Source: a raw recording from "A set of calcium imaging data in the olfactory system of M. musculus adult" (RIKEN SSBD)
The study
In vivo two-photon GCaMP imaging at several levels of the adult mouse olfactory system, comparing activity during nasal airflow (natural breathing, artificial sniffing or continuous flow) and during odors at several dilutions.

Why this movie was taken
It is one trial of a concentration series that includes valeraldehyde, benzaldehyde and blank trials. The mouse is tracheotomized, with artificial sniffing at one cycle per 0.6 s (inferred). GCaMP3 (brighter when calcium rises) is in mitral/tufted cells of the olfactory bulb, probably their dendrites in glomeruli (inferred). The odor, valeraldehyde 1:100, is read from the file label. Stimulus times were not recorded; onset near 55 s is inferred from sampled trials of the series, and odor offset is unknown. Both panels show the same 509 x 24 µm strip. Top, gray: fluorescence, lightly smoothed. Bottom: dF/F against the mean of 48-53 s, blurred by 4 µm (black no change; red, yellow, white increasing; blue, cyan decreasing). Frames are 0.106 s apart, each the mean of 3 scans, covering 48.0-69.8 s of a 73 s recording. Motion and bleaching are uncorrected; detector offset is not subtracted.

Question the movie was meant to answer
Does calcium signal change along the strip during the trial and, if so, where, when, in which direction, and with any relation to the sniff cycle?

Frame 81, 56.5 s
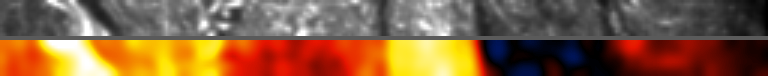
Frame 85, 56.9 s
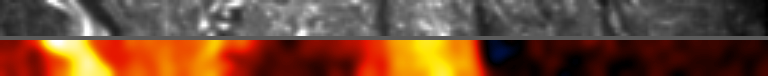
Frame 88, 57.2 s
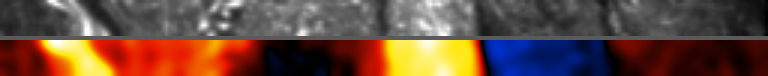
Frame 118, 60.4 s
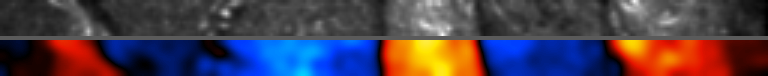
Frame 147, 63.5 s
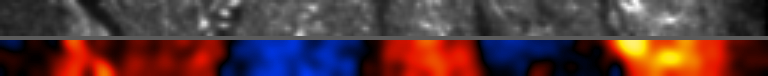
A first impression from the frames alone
The far-end territory is excited twice, skips sniffs in between, and the second excitation has a different spatial pattern. Frames and kymograph: a first burst at about 55.5-55.8 s falls almost to baseline by 56.7-58 s, so more than one sniff passes with little sign of a peak. A second response then builds over several sniffs and outlasts the first. In the kymograph the first burst is nearly even across the sampled line, while the second is strongest in the upper and middle part and weak at the lower end. In the map the first burst (55.4-56.0 s) is diffuse, while the second (59-64 s) has two persistent foci. Established: mitral and tufted cells can differ in latency and inhibition, and GCaMP signal in a glomerulus mixes their dendrites. Inference: the two excitations may come from partly different dendrites, for example early tufted-type and late mitral-type cells, separated by recruited inhibition. Slow depth drift or nonlinear GCaMP3 gain could also change the pattern.

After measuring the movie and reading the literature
One bulb patch fires, falls quiet, fires again
In one recording of a mouse's olfactory bulb, one patch of tissue lit up at about the first sniff of a strong smell, dropped almost to rest for about a second, then fired again sniff by sniff, in largely but not exactly the same structures.

What could not be tested comes first. Whether the two excitations use different cell types needs separate labels, sensory-axon imaging, recorded odor timing and repeats; none exists here. The event is one patch of eight in one trial, absent from the matched patch in four other movies, none of them valeraldehyde.

The time course is real. The far-end patch reaches +116% at 55.6 s, falls to about +9% at 56.8 s, then regrows sniff by sniff to +114% at 60.2 s and +124% at 62.2 s, against a baseline SD of 1.4%. Other patches change near 61.2-61.5 s, probably odor end (inference), so the last bump may be an offset component. Sniffs are weakened, not cleanly skipped.

The spatial claim is half right. The burst already shows the two foci. Yet after lateral registration and correction for map noise, burst and early second-phase maps correlate at 0.95-0.97, not 1, falling to 0.84 at the end. The first reader's refuting result, identical maps up to scaling, was therefore not obtained. Most of the change comes within and after the second response: foci/surround ratios, with foci chosen from the burst, go 2.82, 2.87 at the first rebound sniff, then 3.37.

Several results go against a one-population reading: the residual map difference, a lower ratio (2.1-2.2) in the trough, and surround leading foci in 17-18 of 20 sniff peaks. Slow calcium in thick compartments could also give that order. Similar changes in other responses were found in 3 of 5 patch-trials with unbiased foci, so a general indicator effect is only partly supported.

Processing: three-scan averaging and smoothing cannot make a one-second trough, and the patch was measured from the gray panel, whose dF maps do not depend on detector offset. The smoothing does raise map reliability. Uncorrected motion reaches about 1 um late and may explain part of the late map change; depth shifts are unmeasured. Odor interruption is unlikely, since patch E stays high in the trough.

My reading is one glomerulus-like unit driven hard at first, held down by inhibition or failing input, then escaping (about 65% for this class). The cause is untested.

The nearest paper opened, PMC8059884, reports adapting, facilitating and biphasic glutamate dynamics over inhalations, matched by mitral/tufted calcium. PMC6597857 finds mitral and superficial tufted timing largely overlapping. What is left as new is the burst-trough-regrowth sequence in one trial. The source paper was not readable and may plot it.

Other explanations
1. Partly different dendrites, e.g. early tufted then late mitral (first reader). Needed tests: separately labelled cells, recorded odor timing, repeats; none can be run here. For: reliable map difference, surround-first order in 17-18 of 20 sniffs, trough dip; burst peak at a different cycle phase from the later rhythm (about 0.42 against 0.06 s of 0.6 s), though odor arrival may set the first. The reader's refuting result, identical maps up to scaling, was not obtained. Against: no clear step between burst and first rebound sniff when foci are chosen from the burst (2.82 to 2.87); change continues after the presumed odor end. About 15%.
2. Slow calcium in thick compartments or GCaMP3 nonlinearity as main cause of the map change. For: surround leads foci; adding a 1.4 s low-pass term raises R2 from 0.972 to 0.985. Against: extra parameters always help; not specific. About 45%.
3. Lateral or depth drift as main cause of the map change. For: change is greatest late, when y drift is about 1 um. Against: 0-0.25 px at the early second phase, and laterally registered maps still differ; depth is unmeasured. About 25%.
4. Two overlapping glomeruli or out-of-focus neuropil in the burst. Not excluded; about 15%.
5. A gap in odor delivery. Against: patch E averages +148% at 56.6-57.3 s, in the trough. About 3%.
Rivals 2 and 3 concern only the map, not the two excitations.

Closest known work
Nearest: PMC8059884 (opened). Glutamate onto mitral/tufted dendrites shows transient, adapting, facilitating, suppressive and biphasic patterns over inhalations, changing with concentration and matched by calcium in the same glomerulus. Same: multi-sniff nonlinear dynamics of a glomerulus. Left as new: burst, trough and regrowth in one 6 s trial, which the passages read do not describe.
PMC6597857 (opened): mitral/tufted responses to one artificial inhalation can be multiphasic, and mitral and superficial tufted dynamics overlap strongly, so timing alone cannot assign cell type.
PMC8474650 (opened): diverse mitral/tufted glomerular adaptation not seen in input; the extended-data traces were not viewable.
PMC11908152 (opened): glomerular excitation and suppression across concentrations; no delayed regrowth in passages read.
PMC3578271 (opened): OFF responses in juxtaglomerular cells, resembling the 62 s bump.
PMC4672005 (opened): concentration and adaptation reshape temporal profiles of mitral/tufted spiking.
PMC3610170, PMC6397952 (opened): sniff dependence and concentration-change coding; less close.

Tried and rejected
Saturation, repeated frames and display scaling as causes. Registration failed on a software argument, redone. Joint-fit period 0.5925 s dropped for 0.6 s (within-segment estimates). Automatic biphasic search hits in other movies: Bz 1:8100 x 480-600 lie on the rising edge and x 0 is marginal; Bz 1:100 x 440 is a 0.16 rise near odor end; none counted.
My earlier reading that pattern change is a general creep in single-phase responses is narrowed. With foci chosen from each response it appears in the five other patch-trials tested, but that choice is biased. With foci chosen from baseline the ratio rises early in Bz 1:100 G (3.4 to 4.25), Bz 1:100 E (1.6 to 2.2) and Bz 1:8100 F (1.7 to 2.3), hardly in main E (1.76 to 1.95, later 1.69) and not steadily in main B (3.4 to 3.65, later 2.5): 3 of 5, without drift correction. Even in this patch the trend with time over the whole trial is weak when foci come from the burst (rho 0.05) or baseline (0.19); within frames 97-138 it is 0.55-0.77.

